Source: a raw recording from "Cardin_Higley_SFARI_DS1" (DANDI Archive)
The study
MeCP2 regulates gene expression; its loss causes Rett syndrome and its excess causes MECP2 duplication syndrome. The collection holds widefield calcium recordings from awake, head-fixed mice, made to compare large-scale neocortical activity in control, MeCP2 knock-down and MeCP2 overexpression animals.

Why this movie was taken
It is one recording of many, from a control female of the CRISPR MeCP2 study (mouse 22096, day 2, session 1). The clip was not chosen for its content and may be uneventful. No stimulus is listed, and no running or face record is given. Dorsal neocortex, both hemispheres, is seen from above; the picture may be rotated or mirrored. Left: GCaMP fluorescence (470 nm excitation), brighter with pooled neural activity, blood-flow corrected by the authors; each pixel pools many cells. Right: dF/F against each pixel's clip mean, -2.7% (black) to +2.9% (white), smoothed, with dim and noisy pixels damped. Midline and rear-vein changes are likely residual blood signal; mottling is noise. There are 200 frames over 0 to 59.7 s, 0.3 s apart, each averaging three 10 Hz frames. The image is subsampled and enlarged; no motion or bleaching correction was added. Scale unknown.

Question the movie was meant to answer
Does activity across the dorsal neocortex of this awake control mouse change during the clip and, if so, where, when and how similarly in the two hemispheres?

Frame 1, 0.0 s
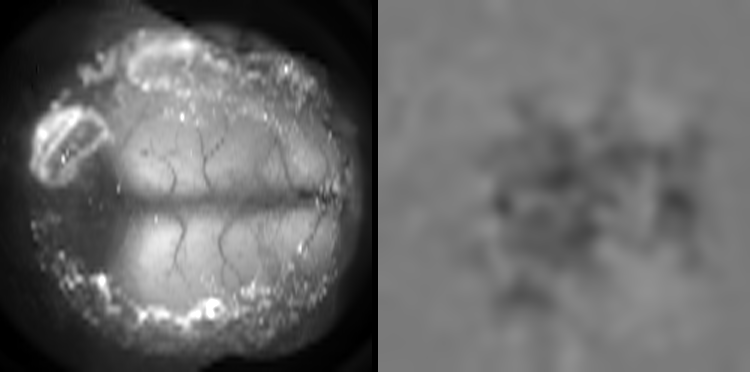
The dorsal neocortex of an awake mouse lies exposed as two hemispheres, separated by the dark midline with its large sinus and crossed by branching surface vessels that absorb light. The hemispheres end broadly against dark tissue at one end, probably overlying the cerebellum, and the opening narrows toward the vein-rich end, which is therefore probably frontal. That would put motor areas near those veins, retrosplenial cortex along the midline behind them and visual areas at the broad rear, though borders cannot be drawn. When neurons fire, calcium enters through voltage-gated channels and binds GCaMP, so each pixel reports the pooled, slowed activity of many cell bodies, dendrites and axons. In other awake mice this activity fluctuates over seconds, mostly in mirrored areas and most tightly near the midline (PMC6510533). MeCP2, a chromatin protein abundant in neurons, may shape these patterns; this control animal provides a reference.

At the outset, pooled activity is modestly below its clip average, by about 0.5 to 1%, across much of medial cortex on both sides, probably a quiet moment between activations. The dips are patchy and only roughly bilateral, while lateral cortex toward the frontal end sits near or slightly above average. The dark spot where veins converge is more likely residual blood signal than neural silence. One frame cannot establish a change.

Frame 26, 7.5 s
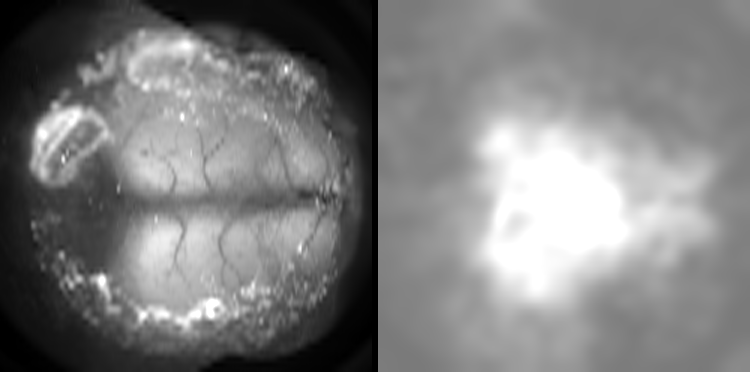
Posterior and central cortex of both hemispheres, probably retrosplenial and visual areas, switches abruptly from relative quiet to strong, shared activation, and medial frontal cortex was active before it. Paired frontal patches beside the midline, probably secondary motor cortex, rise briefly at 4.8 s and again from 6.0 s, reaching about 1 to 2% above average by 6.6 s while posterior cortex is still below it. Central and some posterior cortex begins to rise at 7.2 s, and 0.3 s later GCaMP exceeds the top of the dF/F scale over the back and middle of both hemispheres. The already raised front gains little, and the lateral margins rise only modestly.

So rapid and bilateral a rise suggests that many neurons were recruited together, probably by shared thalamic and neuromodulatory drive plus callosal exchange. The frontal lead of about a second could reflect motor preparation or arousal, or excitation sent rearward, since in mice part of secondary motor cortex is reciprocally connected with higher visual areas (PMC5780522). The front holds a plateau before the back jumps, which does not look like one smooth travelling wave. Vessels hold their positions, arguing against brain motion; saturation hides any left-right difference in peak strength.

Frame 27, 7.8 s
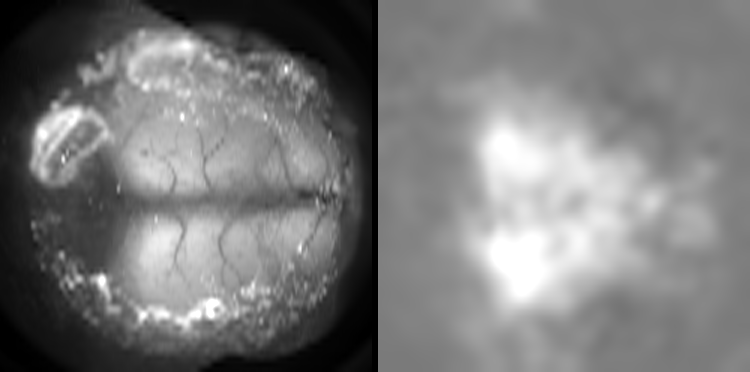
The shared activation begins to break up at the front and in the middle, and the cortex's most active zones are now a pair of posterolateral patches, one on each side, probably visual cortex. Within 0.3 s, central GCaMP eases from above the dF/F ceiling to about 2.3 to 2.5% above average, still strong, while the medial frontal signal drops from nearly 2% to about 0.5%. The posterolateral patches stay at or near the ceiling, so a further rise there could be hidden.

The frontal fall probably means that firing there has already ended and calcium is being pumped out of neurons and unbinding from GCaMP. The visual patches may still be receiving input, or may simply have peaked higher or later. The network thus appears to switch off from the front, the end that was raised first. The saturated patch is larger in one hemisphere, so the match is close but not exact. The fall is quicker than typical blood-flow changes, and the surface vessels do not shift, so brain motion is unlikely to explain it.

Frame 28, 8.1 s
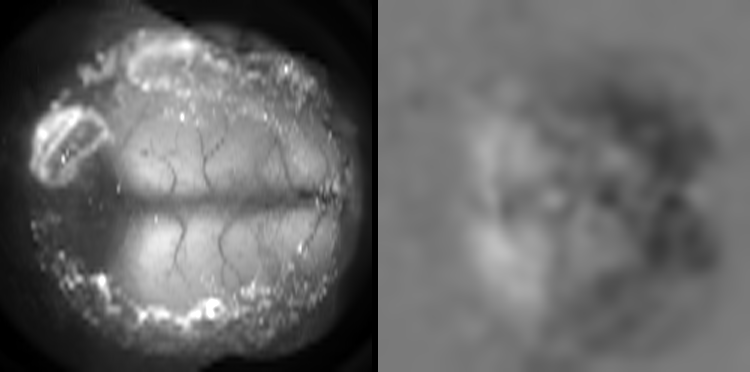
The shared activation now collapses in both hemispheres, with the front leading the way down. Over 0.3 s, the posterolateral patches drop from the dF/F ceiling to well under 1% above average, and central cortex returns close to its clip mean. Firing has probably fallen sharply across the network, leaving calcium clearance and GCaMP unbinding to shape the decay. The probable visual areas therefore had no lasting separate input; they more likely peaked higher or stopped slightly later.

Frontal cortex, probably secondary and lateral motor areas, is already about 1% below average on both sides, though the dip reaches farther laterally in one hemisphere. It could reflect active inhibition or withdrawn excitatory drive, but also a simple return to quiet, since the clip mean includes active moments. Dark spots along the midline are less trustworthy because of residual blood signal. Front and back thus leave the episode in sequence, with a broadly bilateral pattern.

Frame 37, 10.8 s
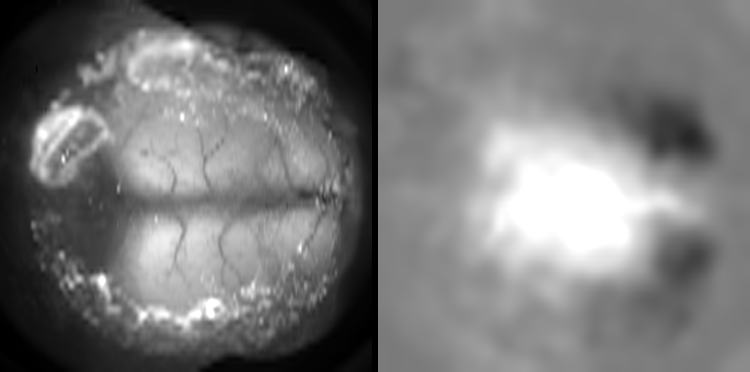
The cortex falls silent after its first activation, recovers from the front, then fires again in a more medial pattern. By 8.4 s GCaMP is below average across both hemispheres, by about 2% in paired medial frontal areas and parts of central cortex. Frontolateral areas, probably lateral motor cortex, recover first: at 9.0 s the trough lies over posterior and central cortex, and by 9.3 s the frontolateral pair is about 1% above average. Suppression and recovery thus both move roughly from front to back. The dip exceeds the modest opening quiet, so a brief suppression seems likelier than a simple return to baseline, perhaps from inhibition or withdrawn thalamic drive.

After a near-average lull, central and posteromedial cortex, probably including retrosplenial cortex, jumps past the dF/F ceiling within the 0.3 s before 10.8 s. The paired frontolateral areas had begun to dip at 10.5 s and now drop farther, more deeply in one hemisphere. This opposition argues against a uniform brightness change and suggests that shared input recruits a posterior medial network as lateral motor activity falls. Signal spanning the midline may include scattered light or blood.

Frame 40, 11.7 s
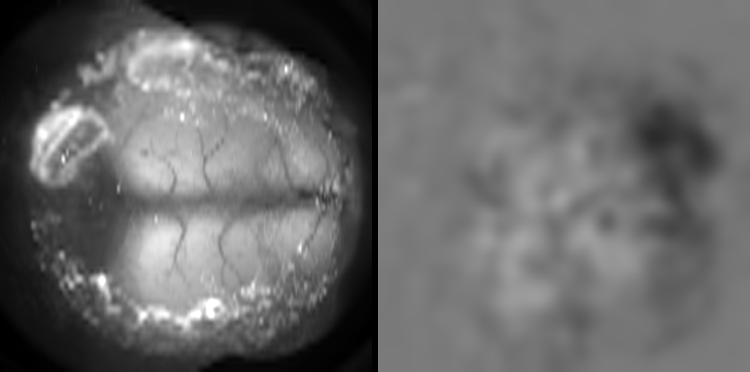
The posterior medial network falls quiet again, while the frontolateral areas, probably lateral motor cortex, follow a different course in each hemisphere. GCaMP over posteromedial and central cortex is still about 2% above average at 11.1 s, about 1.5% at 11.4 s, and close to its mean by 11.7 s. This probably reflects the end of shared firing followed by calcium clearance. As the midline signal fades, paired posterolateral and more central patches briefly remain on both sides, so activity within each hemisphere contributed to the response, beyond any midline blood or scatter.

The frontolateral dips are near 2% on both sides at 11.1 s, but by 11.7 s one has largely recovered while the other persists at about 1.4%. The persistent dip outlasts the posterior activation, so the two are not simply locked in opposition. Local inhibition or unequal thalamic drive could explain the difference. Medial frontal cortex has meanwhile slipped about 1% below average on both sides, so suppression may again be starting at the front, though no widespread trough has yet followed.

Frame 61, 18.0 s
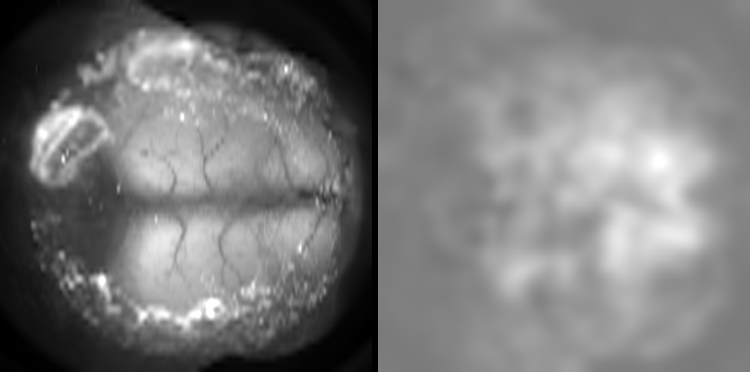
Frontal cortex of both hemispheres now leads two activations in a row, the second strongest in its medial part. A trough follows the earlier posterior episode: by 12.6 s GCaMP is low over posterior and central cortex, while the frontolateral pair, probably lateral motor cortex, is already back at average. From 13.5 s that pair rises to nearly 2% above average, and by 14.1 s most of the cortex joins, with posterior and central areas stronger in one hemisphere. The back then fades first, leaving paired frontal patches at 15.0 s and a clear patch in only one hemisphere by 15.9 s. At 16.8 s posterior and central cortex is low again, more deeply in one hemisphere.

By 18.0 s medial frontal cortex, probably secondary motor, is more than 2% above average on both sides, with milder activity over the rest. The midline between is weaker, so sinus blood alone is an unlikely source. Thalamic, callosal or arousal-related drive probably reached motor networks, perhaps around movement, and posterior cortex only moderately. The peaks differ in shape between hemispheres, suggesting shared recruitment with local differences.

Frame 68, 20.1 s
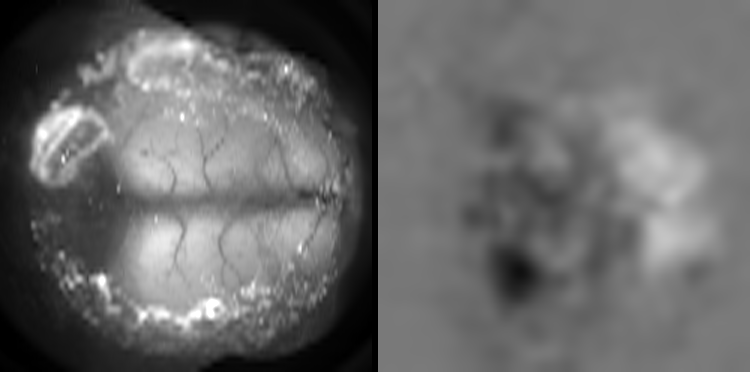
The cortex hands activity from front to back and forward again within about two seconds, so neither end simply follows a global on-off signal. As the frontal activation fades, the posterolateral areas, probably visual cortex, slip slightly below average at 18.6 s. They then climb to about 2% on both sides, one hemisphere peaking at 19.2 s and the other at 19.5 s, while frontolateral zones dip. Medial frontal cortex is already rising again at 19.5 s, the posterior areas fall within 0.3 s, and by 20.1 s the frontal pair remains above average over a quiet back.

This resembles alternating recruitment of visual-retrosplenial and motor networks, perhaps through shifting thalamic drive or long-range cortical connections, though no travelling front is resolved. The visual areas of the two hemispheres differ by a frame at their peak and again in their fall: one drops from clearly active to near the scale's floor in 0.9 s, while its counterpart dips less. Stronger local inhibition or loss of excitatory input could explain that. In other mice monocular visual cortex is also less bilateral than most dorsal areas (PMC6510533). A uniform brightness change cannot produce these patterns.

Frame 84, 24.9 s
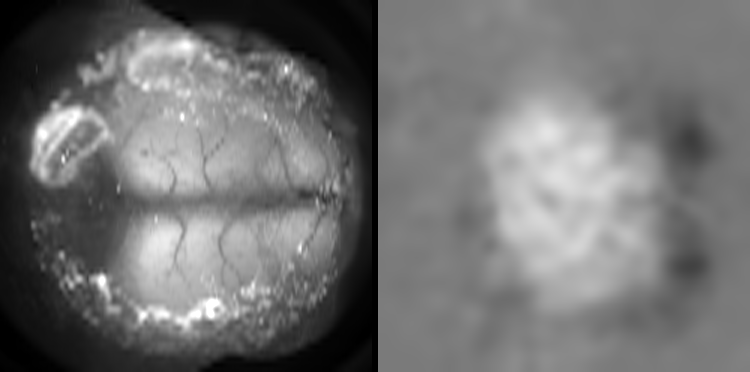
The cortex launches another broad activation, now posterior and central, after several seconds of alternating suppression and recovery. Posteromedial cortex, probably retrosplenial, reaches the dF/F floor in one spot at 20.7 s, then central cortex rebounds to nearly 2% above average on both sides by 21.9 s. It sinks into a bilateral trough by 22.5 s, with only the frontolateral patches raised; by 23.4 s the trough is deepest over frontal and central cortex and weighs more on one hemisphere. From near average at 24.0 s, GCaMP climbs across the back and middle of both hemispheres to about 1.5 to 2% at 24.9 s, probably through shared thalamic, neuromodulatory and callosal drive.

The frontolateral areas, probably lateral motor cortex, do the reverse: they are already about 1% low on both sides at 24.0 s and form distinct paired dips by 24.6 s. This opposition has now recurred, but the joint activation at 14.1 s shows it is not obligatory; it may depend on arousal or movement state. One posterolateral area, probably visual, stays low at 21.6 s while its counterpart is active, yet rises first at 23.7 s and fades first by 24.9 s. Each visual area thus keeps some timing of its own within the shared drive.

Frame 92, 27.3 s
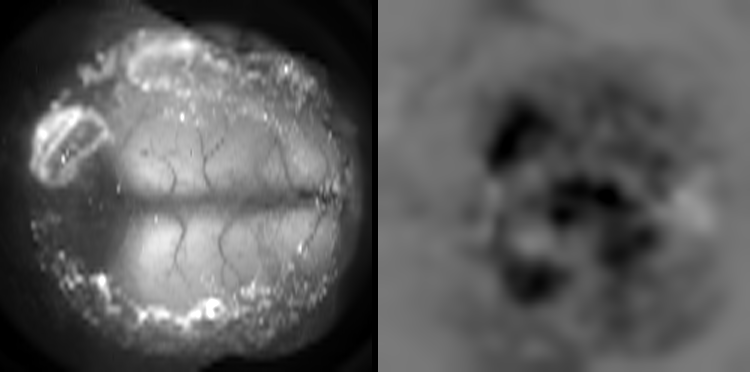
The activation intensifies into a strongly lopsided posterior burst, then gives way to a deep trough. After an easing at 25.2 to 25.5 s, the posterolateral area of one hemisphere, probably visual cortex, and the adjoining medial cortex drive GCaMP past the dF/F ceiling by 25.8 s, while the other posterolateral area reaches only about 2%. The second side saturates too at 26.1 s, over about half the area, but has faded by 26.4 s, when the first still holds a compact ceiling-level patch. Shared input probably recruited both sides, with local recurrent excitation or stronger thalamic drive prolonging one. An eye movement is one possible source, since in mice saccades bring direction-specific pulvinar input to visual cortex (PMC9534749). The frontolateral dips largely fill in near the peak and return at 26.4 s, again showing flexible opposition.

At 27.0 s central cortex is sinking inside a ring of milder activity that includes medial frontal cortex beside the front veins. By 27.3 s both posterolateral areas have plunged more than 2% below average, probably through inhibition or withdrawn excitation. The paired dips are nearly equal although the burst was not. The midline trough and the patch by the front veins may include residual blood signal.

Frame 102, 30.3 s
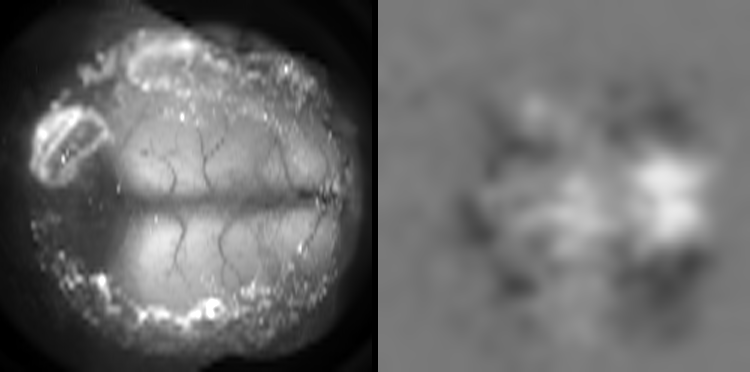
The cortex sinks into its broadest, deepest trough so far, then rebounds from the front. By 27.9 s GCaMP is at or near the dF/F floor over much of both hemispheres, while the frontolateral margins, probably lateral motor cortex, are largely spared. Following the strong posterior burst, this fits network suppression through inhibition, potassium-driven adaptation or withdrawn thalamic drive. Delayed vessel dilation after activity can also absorb light, so incompletely corrected blood signal may deepen the trough, especially where it lingers along the midline.

Posteromedial cortex, probably retrosplenial and medial visual, recovers first on both sides by 28.8 s, while central and medial frontal cortex stays about 2% low; at 29.4 s much of it is still partly suppressed. Then, from 29.7 to 30.3 s, paired medial frontal patches climb from below average to about 2% above it, with a milder central rise, while frontolateral areas dip, more in one hemisphere. Medial and lateral parts of frontal cortex, perhaps secondary motor and orofacial motor areas, can therefore diverge. The close match of the medial pair suggests shared drive, but its proximity to the front veins calls for caution.

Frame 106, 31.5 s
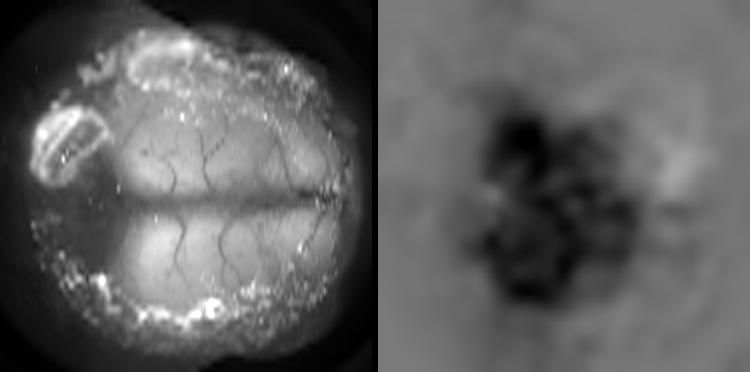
The cortex withdraws activity from its back and centre within about a second, while the front is spared. The trough starts in the paired posterolateral areas, probably visual, which are already dipping at 30.3 s. The medial frontal activation fades from 30.6 s, slightly earlier in one hemisphere, and by 30.9 s both visual areas are nearly 2% below average. Posteromedial and central cortex joins by 31.2 s as those sites ease slightly, and GCaMP then falls by another percent or so, toward the dF/F floor posteriorly, across both hemispheres by 31.5 s. The suppression is shared but uneven: it is deepest in the posterolateral area of one hemisphere and more continuous through the other, while a mild frontal elevation remains mainly on the first side.

Only modest central activity and no posterior burst came just before, so local adaptation explains this trough less well than the last; withdrawn thalamic or arousal-related drive, or recruited inhibition, seems likelier. The steep final step, far from the frontal activation that preceded it, also fits poorly with delayed vessel dilation, and the stable vessels argue against motion.

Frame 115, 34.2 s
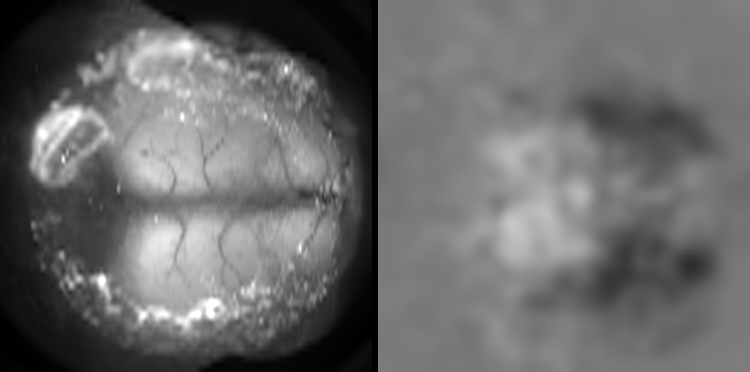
The cortex climbs out of its trough region by region, then shifts from frontal to posterior-central activity. Medial frontal cortex, probably secondary motor, recovers to peak at about 1.5 to 2% on both sides at 32.1 s while much of the back is still low, so the one-sided frontal elevation at 31.5 s was brief. By 32.4 s that pair is already waning and most of the trough has lifted, but one posterolateral area, probably visual, stays near the dF/F floor. It remains more than 1% low at 33.0 s, then rises above average at 33.3 s and to about 1% at 33.6 s, with no matching patch opposite. Local inhibition followed by rebound or renewed thalamic input could explain this; a shared withdrawal of drive alone cannot.

By 34.2 s posteromedial and central cortex is moderately active on both sides, more strongly near the midline of that hemisphere, while its lateral patch and the frontal pair have faded. Frontolateral areas, probably lateral motor, dip bilaterally, deeper on the same side. This repeats the flexible front-back opposition and probably reflects shifting network drive rather than global arousal alone.

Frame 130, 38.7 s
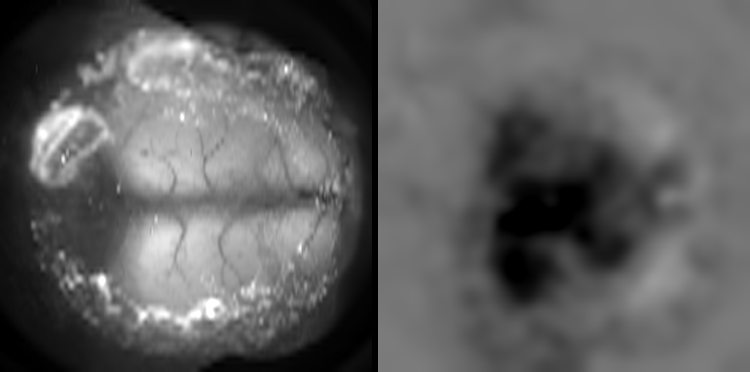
The cortex passes through a trough, fires a second strongly lopsided posterior burst, then drops into deep posterior-central suppression. The activity of 34.2 s fades by 34.8 s, and by 35.1 s posteromedial, central and frontal cortex is about 1.5 to 2% below average on both sides. By 36.3 s posterior and central cortex is broadly active, and from 36.6 to 37.2 s the posterolateral area of one hemisphere, probably visual and on the side of the longer-lasting burst at 26.4 s, reaches the dF/F ceiling while its counterpart stays near 1 to 1.5%. Shared drive probably recruited both sides, with local recurrent excitation or lateralised input, perhaps around an eye movement, amplifying one. The frontolateral areas stay below average throughout.

By 37.5 s the burst has collapsed, and medial frontal cortex, probably secondary motor, then rises to between 1 and 2% on both sides by 38.1 s, though the nearby veins may contribute. At 38.7 s posterior and central cortex is about 2% low on both sides, slightly more on the burst side, consistent with adaptation or recruited inhibition. But posteromedial cortex of the other hemisphere, which was less active, sinks nearly as far, so withdrawn shared drive or delayed vessel dilation probably contributes too.

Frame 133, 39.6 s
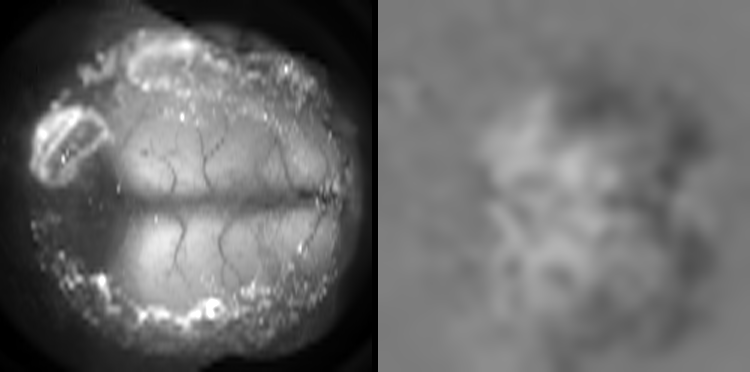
The cortex deepens its suppression, then escapes from it almost at once. By 39.0 s the trough reaches the dF/F floor across posterior and central cortex and extends into medial frontal cortex, still covering more of the posterolateral area on the earlier burst side. It eases unevenly by 39.3 s: the opposite posterolateral area, probably visual, recovers first, while posteromedial cortex and the burst side stay near the floor. Within the next 0.3 s, posterior and central GCaMP on both sides leaps by roughly 3% to slightly above average.

So synchronous a recovery suggests that shared thalamic or neuromodulatory drive returned, perhaps as inhibition lifted; the burst side's lag still leaves room for local adaptation. Delayed vessel dilation, raised at 38.7 s, now looks less likely as the main cause, since blood signal usually recovers more slowly, and the stable vessels argue against motion. The frontal areas do not share the rebound. Frontolateral cortex, probably lateral motor, joined the trough by 39.0 s and remains about 1% low at 39.6 s, as medial frontal cortex does, so back and front differ in how fast they recover.

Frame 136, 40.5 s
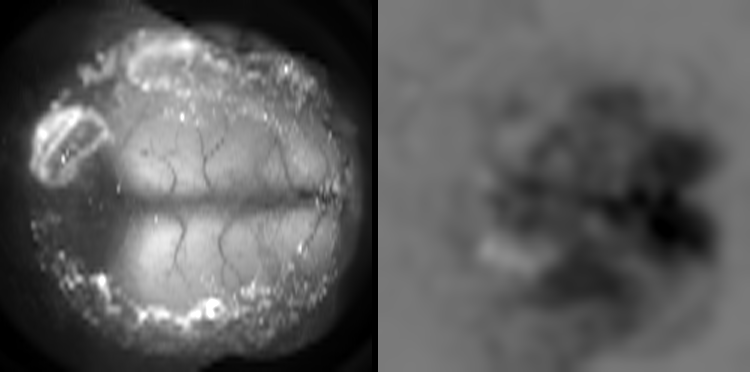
The cortex's recovery lasts well under a second before a new suppression sets in, this time led by the front. At 39.9 s posterior cortex is still mildly active on both sides while medial frontal areas, probably secondary motor, are about 1% low. By 40.2 s these form deep paired dips as the back fades, and by 40.5 s one approaches the dF/F floor, its counterpart is slightly shallower, and central, lateral and posteromedial cortex is low on both sides. Only a patch near the rear edge of the more deeply suppressed hemisphere, probably in medial visual or retrosplenial cortex, still holds near its average.

The trough at 31.5 s began in the posterolateral areas and spared the front, so suppression has no fixed starting place. With no strong burst just before, withdrawn thalamic or arousal-related drive seems likelier than adaptation, and the surviving patch may keep local input or may simply fall later. The low signal along the midline and front veins may be partly blood, but the paired lateral dips are harder to explain that way.

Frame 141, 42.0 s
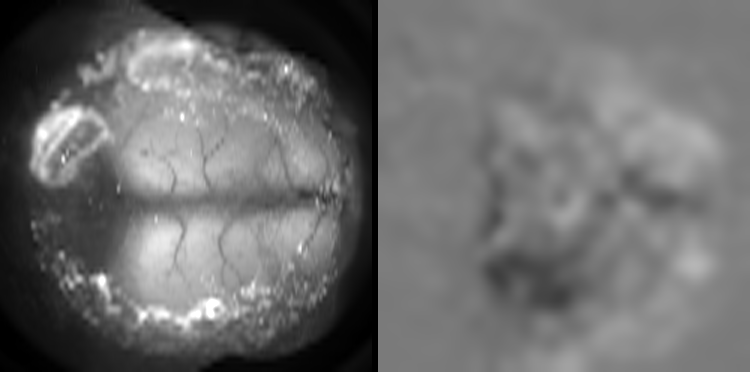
The cortex passes its suppression backward and outward, then recovers from the middle. The rear-edge patch that survived at 40.5 s slips slightly below average by 40.8 s, so it was probably just later to fall. The trough fills central cortex by 41.1 s as medial frontal cortex begins to recover, and by 41.4 s both posterolateral areas, probably visual, are more than 1% low, more deeply on the former patch's side. Posteromedial cortex is near average by 41.7 s, yet those lateral sites stay suppressed; by 42.0 s only the deeper one clearly remains.

This staggered order, roughly from front to back over about a second, suggests successive withdrawal of thalamic or corticocortical drive, with local inhibition probably prolonging the lateral dips; a smooth travelling wave is not resolved. Frontolateral areas, probably lateral motor cortex, begin to recover at their outer margins from 40.8 s and stand about 1% above average on both sides by 41.7 s, alongside posteromedial recovery, again showing that front-back opposition is flexible. The lingering dark midline near the front veins is probably residual blood signal.

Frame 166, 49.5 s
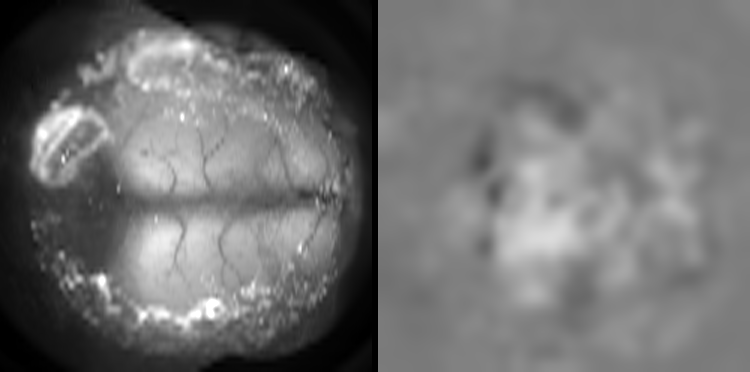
The cortex passes through a milder, unsettled spell broken by one brief broad activation, then recruits posterior and medial areas unevenly. By 43.2 s posterior and central cortex is about 1% up on both sides, including the visual site that was suppressed at 42.0 s, but that site falls nearly 2% below average again at 43.8 s while its counterpart barely dips. At 44.4 s medial frontal cortex is low between raised frontolateral patches, and its dip persists on one side at 45.6 s, perhaps partly as residual blood signal beside the veins. At 47.4 s posterior, central and medial frontal cortex of both hemispheres rises together to about 1.5% and fades by 48.0 s. The frontolateral areas, probably lateral motor, dip as it does so, to about 1% below average. Shared drive thus recruited a medial and posterior network against lateral motor cortex.

After weak, patchy activity at 48.3 s, posteromedial GCaMP, probably retrosplenial and medial visual, approaches the dF/F ceiling by 49.5 s, more strongly in the hemisphere of that repeatedly suppressed site. Medial frontal cortex also rises without paired frontolateral dips, again making the opposition optional. Dark spots along the rear edge are unexplained, but the vessels hold their positions, so motion is an unlikely source of the asymmetry.

